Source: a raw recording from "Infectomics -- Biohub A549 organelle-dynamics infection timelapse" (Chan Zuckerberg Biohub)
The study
The archive films live A549 human lung adenocarcinoma cells carrying fluorescent reporters, with and without flavivirus, by light-sheet fluorescence and label-free imaging. With this marker there are 4 uninfected fields (A4) and 16 Zika virus fields, MOI 5 (B4). Fields of one well can overlap, so they are not independent replicates.

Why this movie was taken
It is a no-virus control for the Zika fields; no virus or vehicle was added. Left: fluorescence, green = G3BP1 (cytosolic; gathers in stress granules), magenta = pAL17 (viral infection reporter). From general knowledge, not the record, such sensors are anchored in the endoplasmic reticulum and move into the nucleus once cut by viral protease. Right: label-free phase of the same field, one plane. 67 frames, 30 min apart, from 3 to 36 h after the other wells were infected (taking the archive's 'hours post perturbation' as the first frame); 0.227 µm per pixel. Fluorescence is a projection that may not span the cells' whole depth, at gamma 0.7 and fixed contrast; the brightest parts can saturate. Bleaching, drift and focus are uncorrected.

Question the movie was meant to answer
Without virus, how do the distribution and brightness of G3BP1 and the reporter, and the cells' shape and number, behave over this period, if they change at all?

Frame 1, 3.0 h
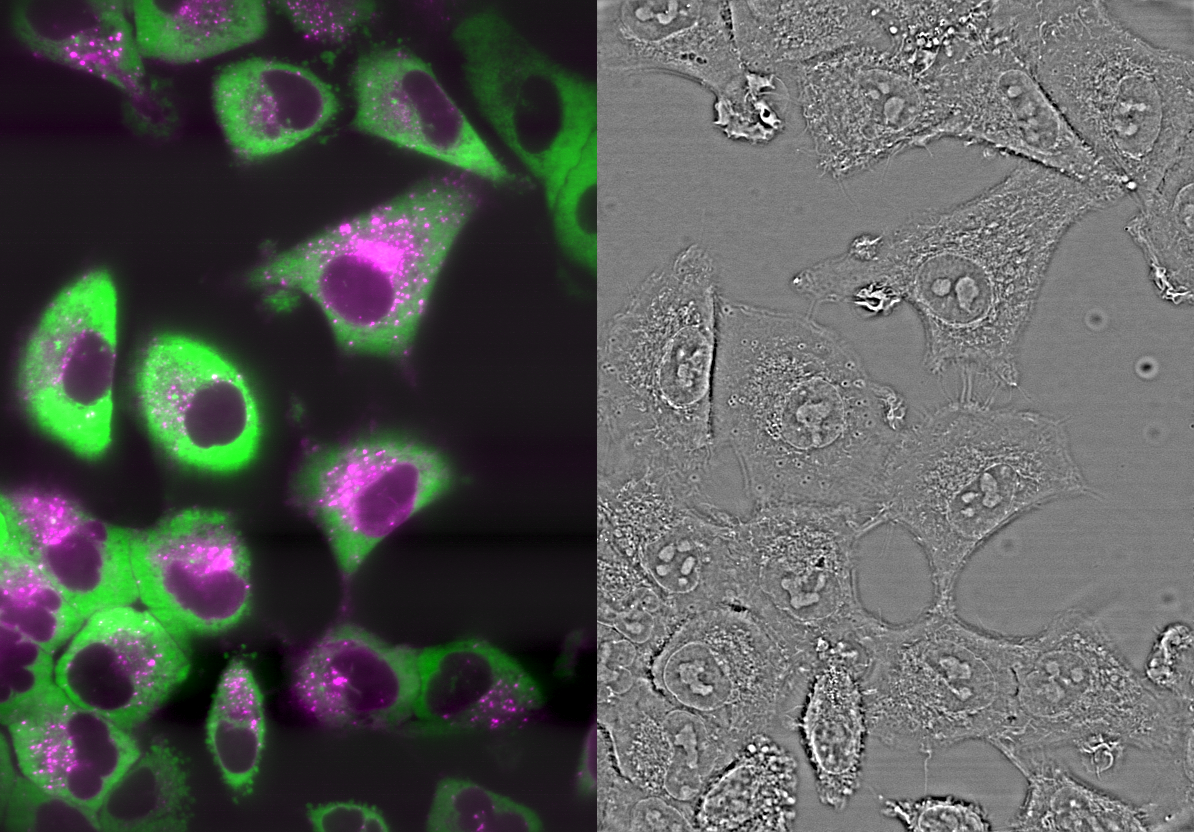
These uninfected A549 cells are at rest, with G3BP1 dispersed and the viral reporter mostly outside the nucleus. G3BP1 is an RNA-binding protein that normally stays soluble in the cytosol. When stress stalls translation initiation, released mRNA lets it condense into stress granules. Here it fills the cytoplasm smoothly and leaves the nuclei dark, with no clear granules. A few small bright spots in the strongest expressers coincide partly with reporter puncta, so they are more likely vesicular or bleed-through than stress granules. Expression differs widely between neighbours.

The pAL17 sensor, if it is the usual ER-anchored type, should enter the nucleus only after viral protease cuts it. A thin reporter rim around many nuclei supports anchoring in the ER and nuclear envelope, but most signal lies in patches beside the nucleus and scattered puncta, suggesting that some reaches Golgi or lysosome-like compartments. The faint nuclear haze cannot be cleavage by virus; it may come from envelope above and below the nucleus, free reporter or out-of-focus light, and sets the baseline for the Zika fields.

Phase shows mostly spread, subconfluent cells with intact nuclei, prominent nucleoli, ruffling edges and thin fibres trailing between neighbours. Several nuclei in the crowded group are already deeply lobed, so lobing needs neither virus nor long imaging. A narrow, granular cell is contracted, perhaps detaching or migrating.

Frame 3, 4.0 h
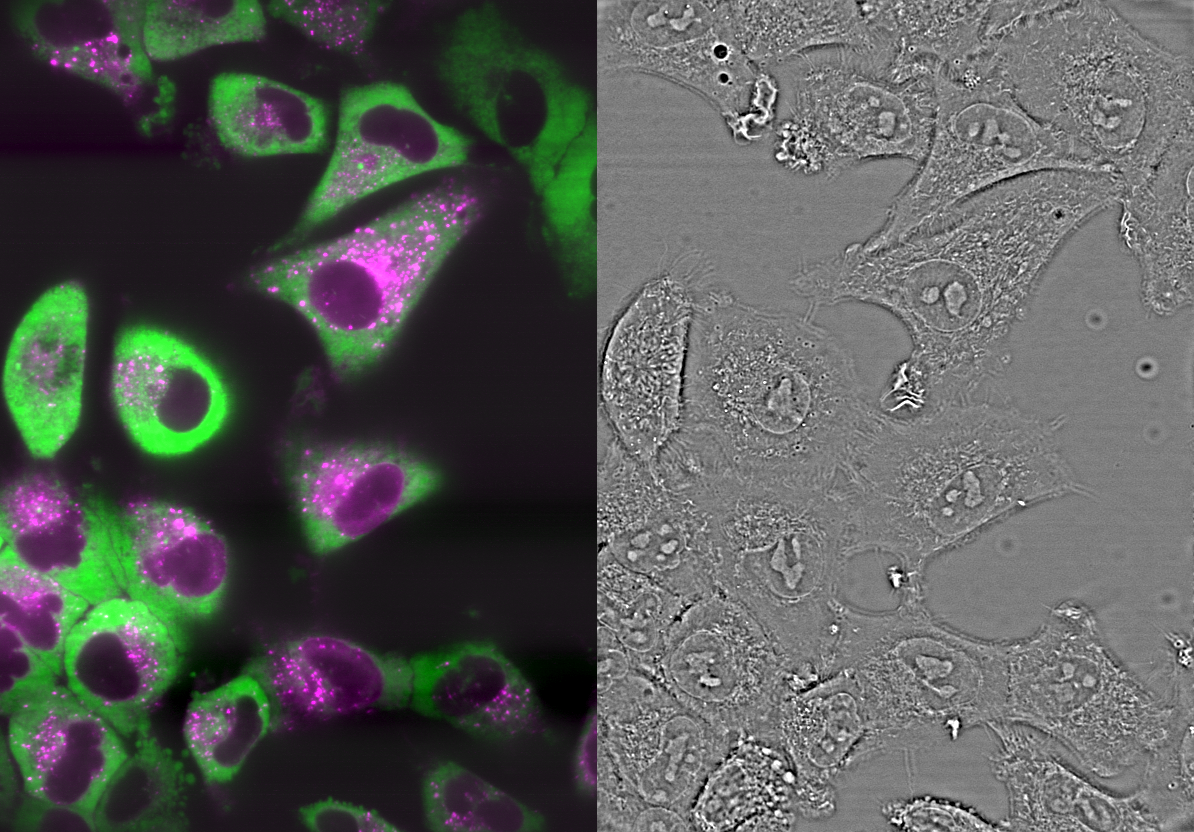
The uninfected cells are remodelling and migrating without any sign of a stress response: G3BP1 stays diffuse, with no stress granules. The narrow, granular cell has widened and flattened within an hour, its nucleus now clear in phase, so it was respreading rather than detaching as I suggested. An upper cell has pushed a long protrusion along its neighbour's edge, and the small gap enclosed by cells below has shrunk as their margins advance. Ruffles come and go within 30 min, as expected of rapid actin turnover, and some carry G3BP1-filled cytoplasm.

In the bright G3BP1 cell at the left, the sharp nuclear void and nucleoli have been lost while the body has thickened, leaving fibres at its tip. It may be entering mitosis, with envelope breakdown admitting G3BP1, or its nucleus may simply have left the focal plane.

The reporter remains mainly perinuclear and punctate. In the large triangular cell its compact patch has loosened into more scattered puncta, probably ordinary vesicle traffic. Slightly stronger haze over some nuclei could reflect changing cell depth.

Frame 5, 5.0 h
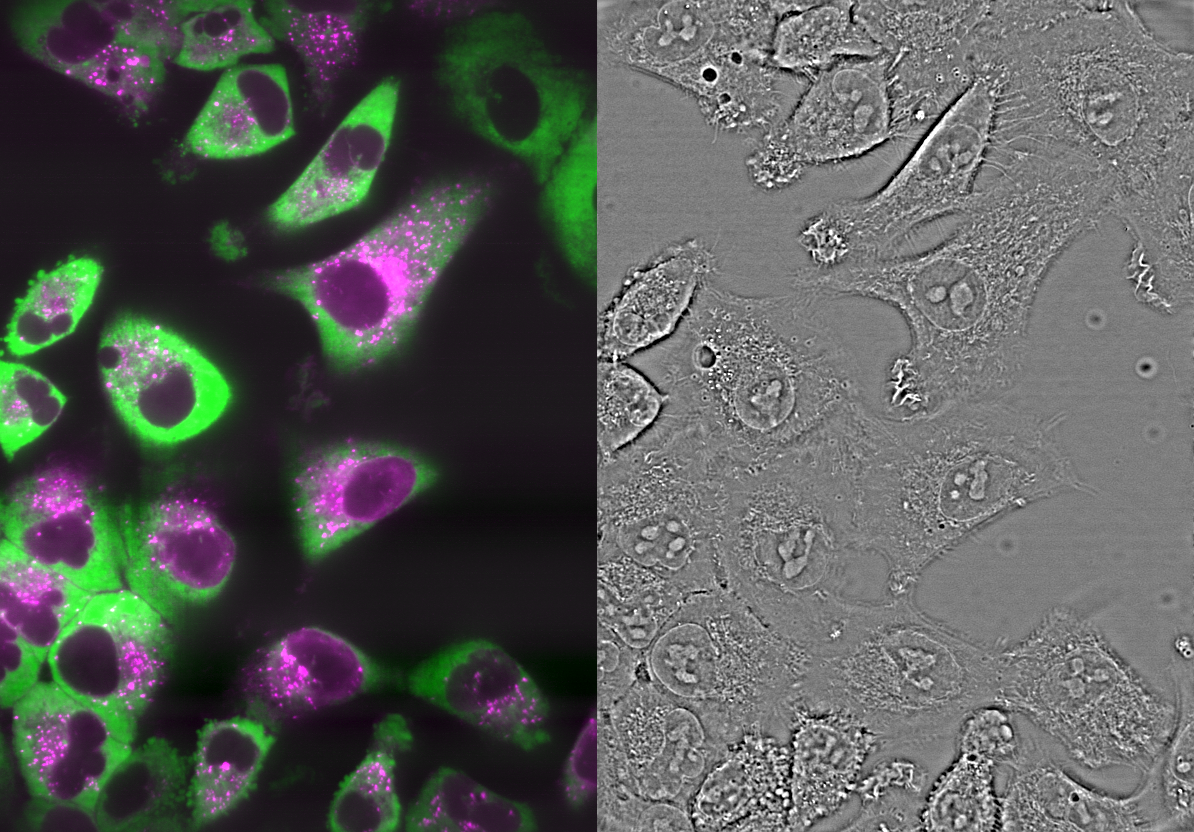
The bright G3BP1 cell at the left was in mitosis, and it has now divided, settling the question I left open. By 4.5 h it had become two small, rounded, blebbing daughters, each with a small central zone excluding G3BP1, probably condensed chromatin. By 5.0 h both daughters are elongating and respreading around larger, lobed, G3BP1-free nuclei, although the upper one still blebs. The new envelopes have evidently restored the nuclear barrier within about 30 min, and the lobes probably reflect incomplete nuclear expansion. Both daughters inherited reporter puncta, and neither shows marked nuclear reporter accumulation, a useful baseline for the Zika fields.

Its neighbour has acquired a round vacuole that excludes G3BP1, possibly a macropinosome. The upper triangular cell has contracted into a spindle, with retraction fibres along one flank and a ruffling front opposite, consistent with polarised migration. The large reporter-rich cell has regained its compact juxtanuclear patch, so the earlier loosening was reversible. No stress granules have appeared.

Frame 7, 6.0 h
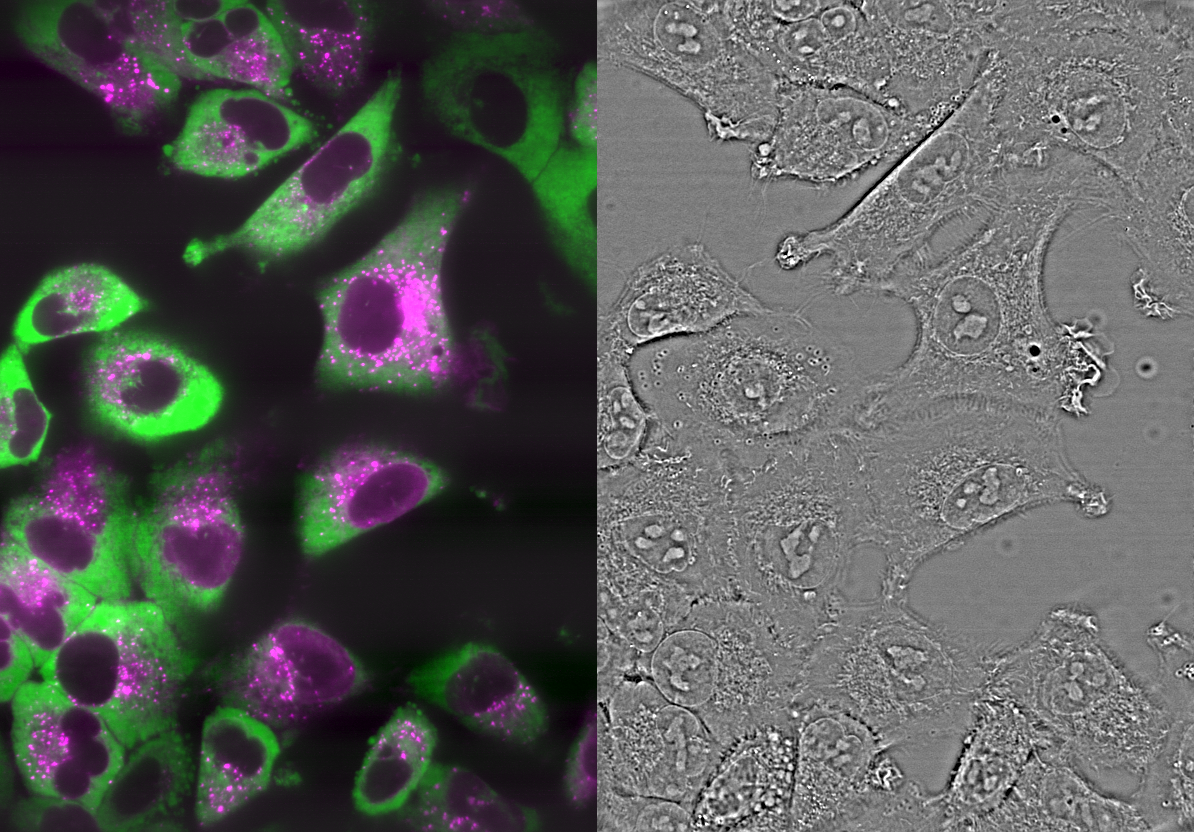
The daughter cells are completing their exit from mitosis. The upper one has stopped blebbing, flattened into a polarised shape, and rounded its G3BP1-free nucleus from lobed to oval, which supports continued nuclear expansion after division. The cleft between its lobes has narrowed rather than vanished: a thin streak of G3BP1, with faint reporter beside it, still enters the nucleus, probably cytoplasm caught in a fold of the new envelope. The lower daughter is spreading more slowly, and its nucleus is still indented.

Their neighbour lost its large vacuole by 5.5 h and now has many small phase-visible vesicles toward its periphery, so the vacuole may have shrunk or broken up. In the reporter-rich cell, ruffling has shifted from the lower tip to one flank, and a G3BP1-excluding vacuole has appeared just behind the new ruffle. That strengthens macropinocytosis as the likely explanation. Faint reporter signal in the ruffle suggests that some sensor reaches the plasma membrane, so some puncta may be endosomes.

The spindle cell's broad ruffle has collapsed to a G3BP1-filled knob on a stalk, while its nucleus has advanced toward that end. No stress granules or nuclear reporter accumulation have developed.

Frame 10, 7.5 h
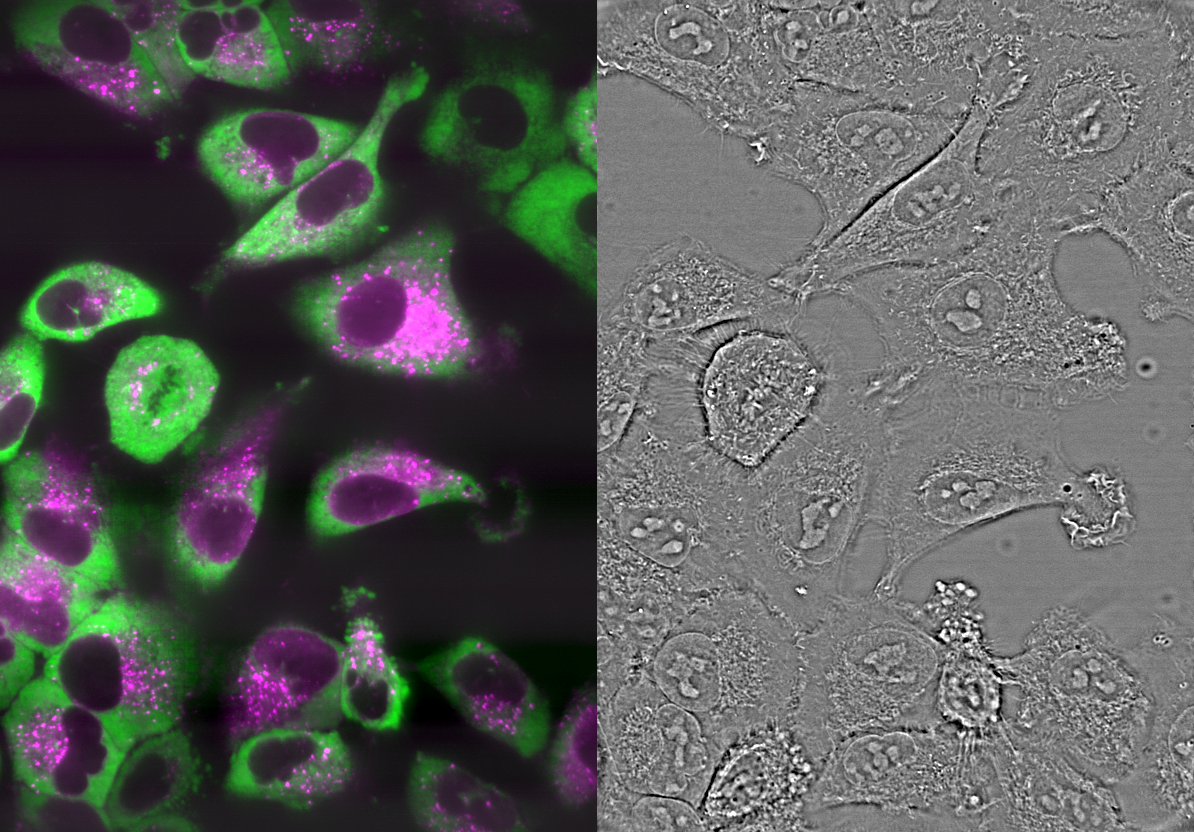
Another uninfected cell has entered mitosis: the bright neighbour of the earlier daughters. At 7.0 h its round nucleus still excluded G3BP1. By 7.5 h the cell has rounded up on radiating retraction fibres, and G3BP1 fills it except for an irregular central band, probably chromosomes gathering at a metaphase plate. Envelope breakdown and much of chromosome congression therefore fit within about 30 min. Reporter puncta cluster beside the band, and G3BP1 forms no obvious granules. Its lower brightest level probably reflects redistribution as the cell rounds, not loss.

The spindle cell's polarity was not fixed as I implied: its lower knob briefly broadened, then withdrew, and a G3BP1-filled protrusion now extends from the opposite end. The central cell's knob has opened into a cup-like ruffle with a vacuole behind it, again suggesting macropinocytosis.

Lower down, a narrow cell has pushed between neighbours behind a blebbing front, its nucleus trailing. That intact nucleus favours migration over death, though early apoptosis remains possible.

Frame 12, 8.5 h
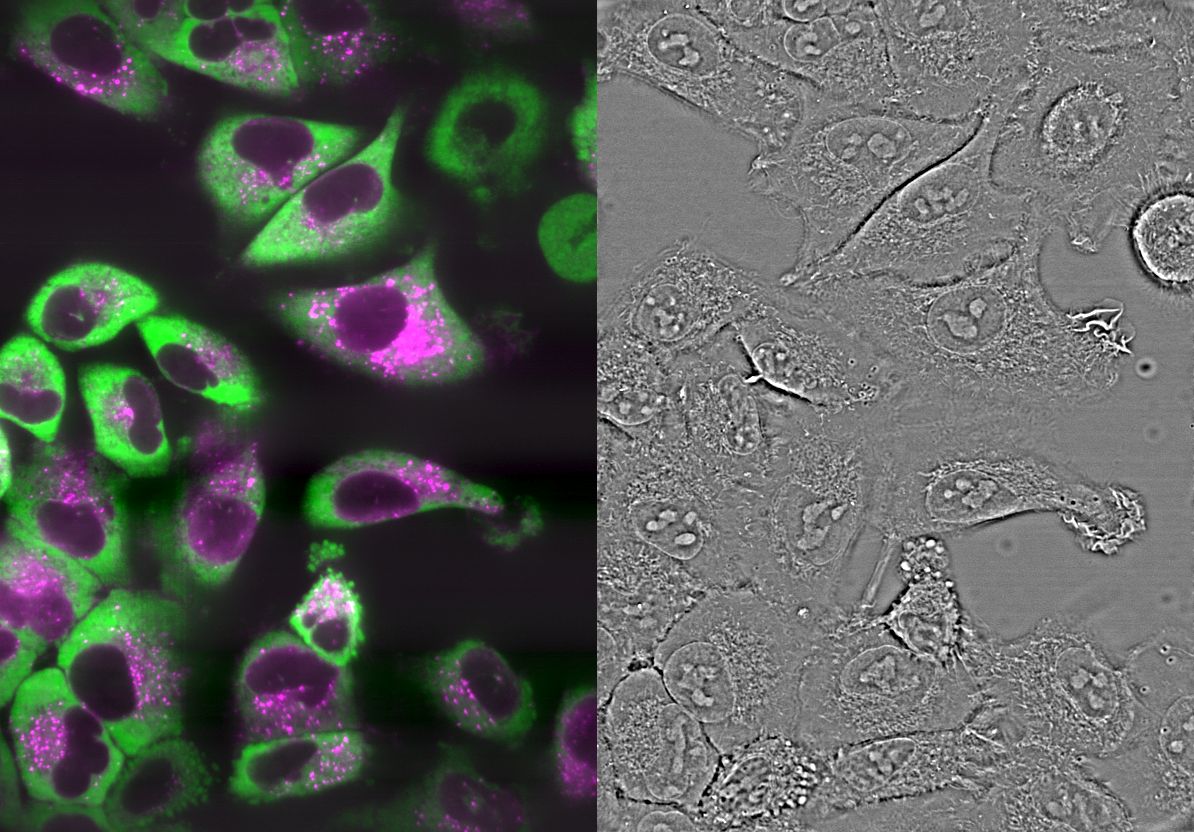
The second dividing cell has completed mitosis and its daughters are already re-entering interphase. By 8.0 h it had split into two angular daughters with small, irregular G3BP1-free nuclei. By 8.5 h those nuclei are larger and bean-shaped and the daughters are flattening, matching the timing of the first division. Reporter puncta gather on the concave side of at least the lower daughter's nucleus, probably around the centrosome and reassembling Golgi.

The bright cell at the right edge has rounded abruptly since 8.0 h, and G3BP1 now fills it without a clear nuclear void, most likely another mitotic entry. The dim cell above it has contracted around a granular, less sharply bounded nucleus, and could be in prophase.

The narrow cell smoothed, then resumed blebbing, with its nucleus intact; this reversibility weakens apoptosis. The central cell has released its long tail, leaving fibres behind, while its opposite ruffle collapsed and reformed: rear retraction during migration. G3BP1 still forms no clear stress granules.

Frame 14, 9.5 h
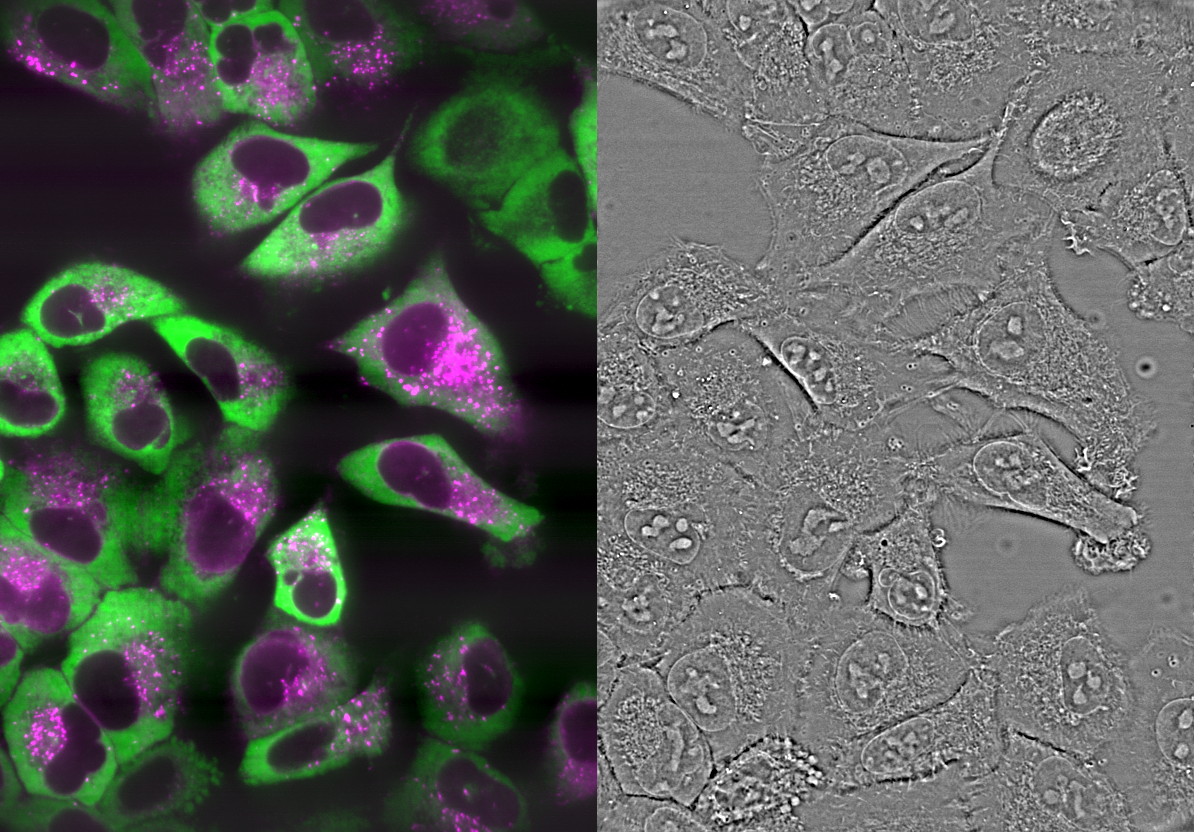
A third mitosis has finished: the rounded cell at the right edge had split into two by 9.0 h, and by 9.5 h its daughters are flattening around G3BP1-free nuclei, the upper one already ruffling at its free margin. As before, cytokinesis and the start of respreading took about an hour. The dim cell above has not rounded, and its nucleus remains granular in phase, so my prophase suggestion is weaker.

The narrow cell lost nearly all its blebs and flattened into an angular shape with an intact main nucleus, making apoptosis unlikely. Blebbing was probably a temporary contractile, weakly adhesive state. A small G3BP1-excluding body lies against that nucleus; it has the same reporter rim and the same fine outline in phase as the nucleus, so it is probably a nuclear bud or micronucleus rather than a fluid vacuole.

The reporter-rich cell has turned its front downward, with puncta entering the new extension, while the central cell broadens behind its ruffle; fine fibres between them suggest recent margin retraction. Neither puncta relocation nor division produced stress granules or clear nuclear reporter accumulation, so both belong to the uninfected baseline.

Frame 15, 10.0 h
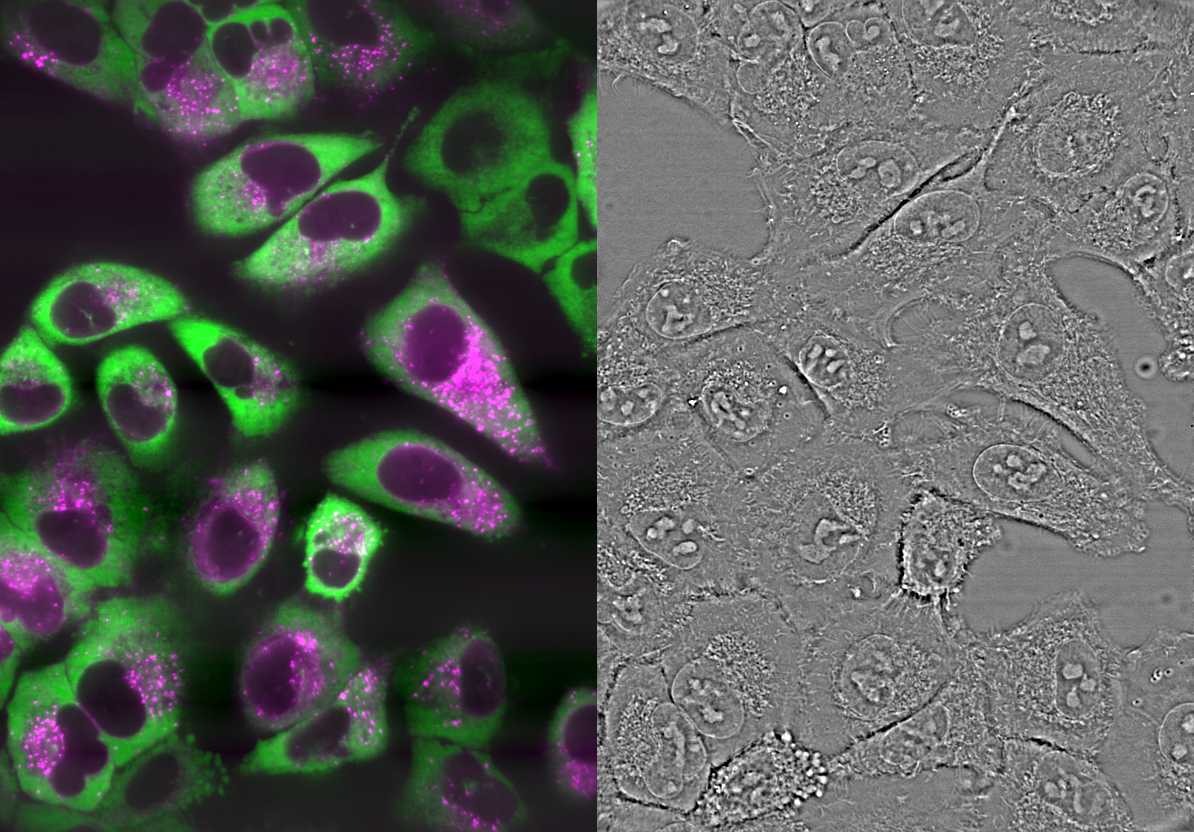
The narrow cell has switched back from adhesive spreading to contraction. Its angular outline has rounded up and small G3BP1-filled blebs surround its margin, while its main G3BP1-free nucleus persists. My 9.5 h note treated the flattening as an end to blebbing too soon: this looks like recurrent cortical contraction with weak adhesion, probably actomyosin-driven. The intact nucleus still argues against apoptosis, though only its later fate can settle that. Its bright G3BP1 spots overlap reporter puncta, so they remain poor evidence for stress granules. A dim cell along the lower edge, granular and blebbing since the start, still carries rounded blebs seven hours later with its nucleus outlined, so prolonged blebbing occurs without virus and without death.

The reporter-rich cell has withdrawn its side spikes and lengthened downward, with puncta streaming from the juxtanuclear patch to the tip, continuing its polarisation. The central cell has replaced its tip ruffle with a flatter lamella, consistent with a shift from ruffling to adhesion. Neither cell's nucleus gained clear reporter signal.

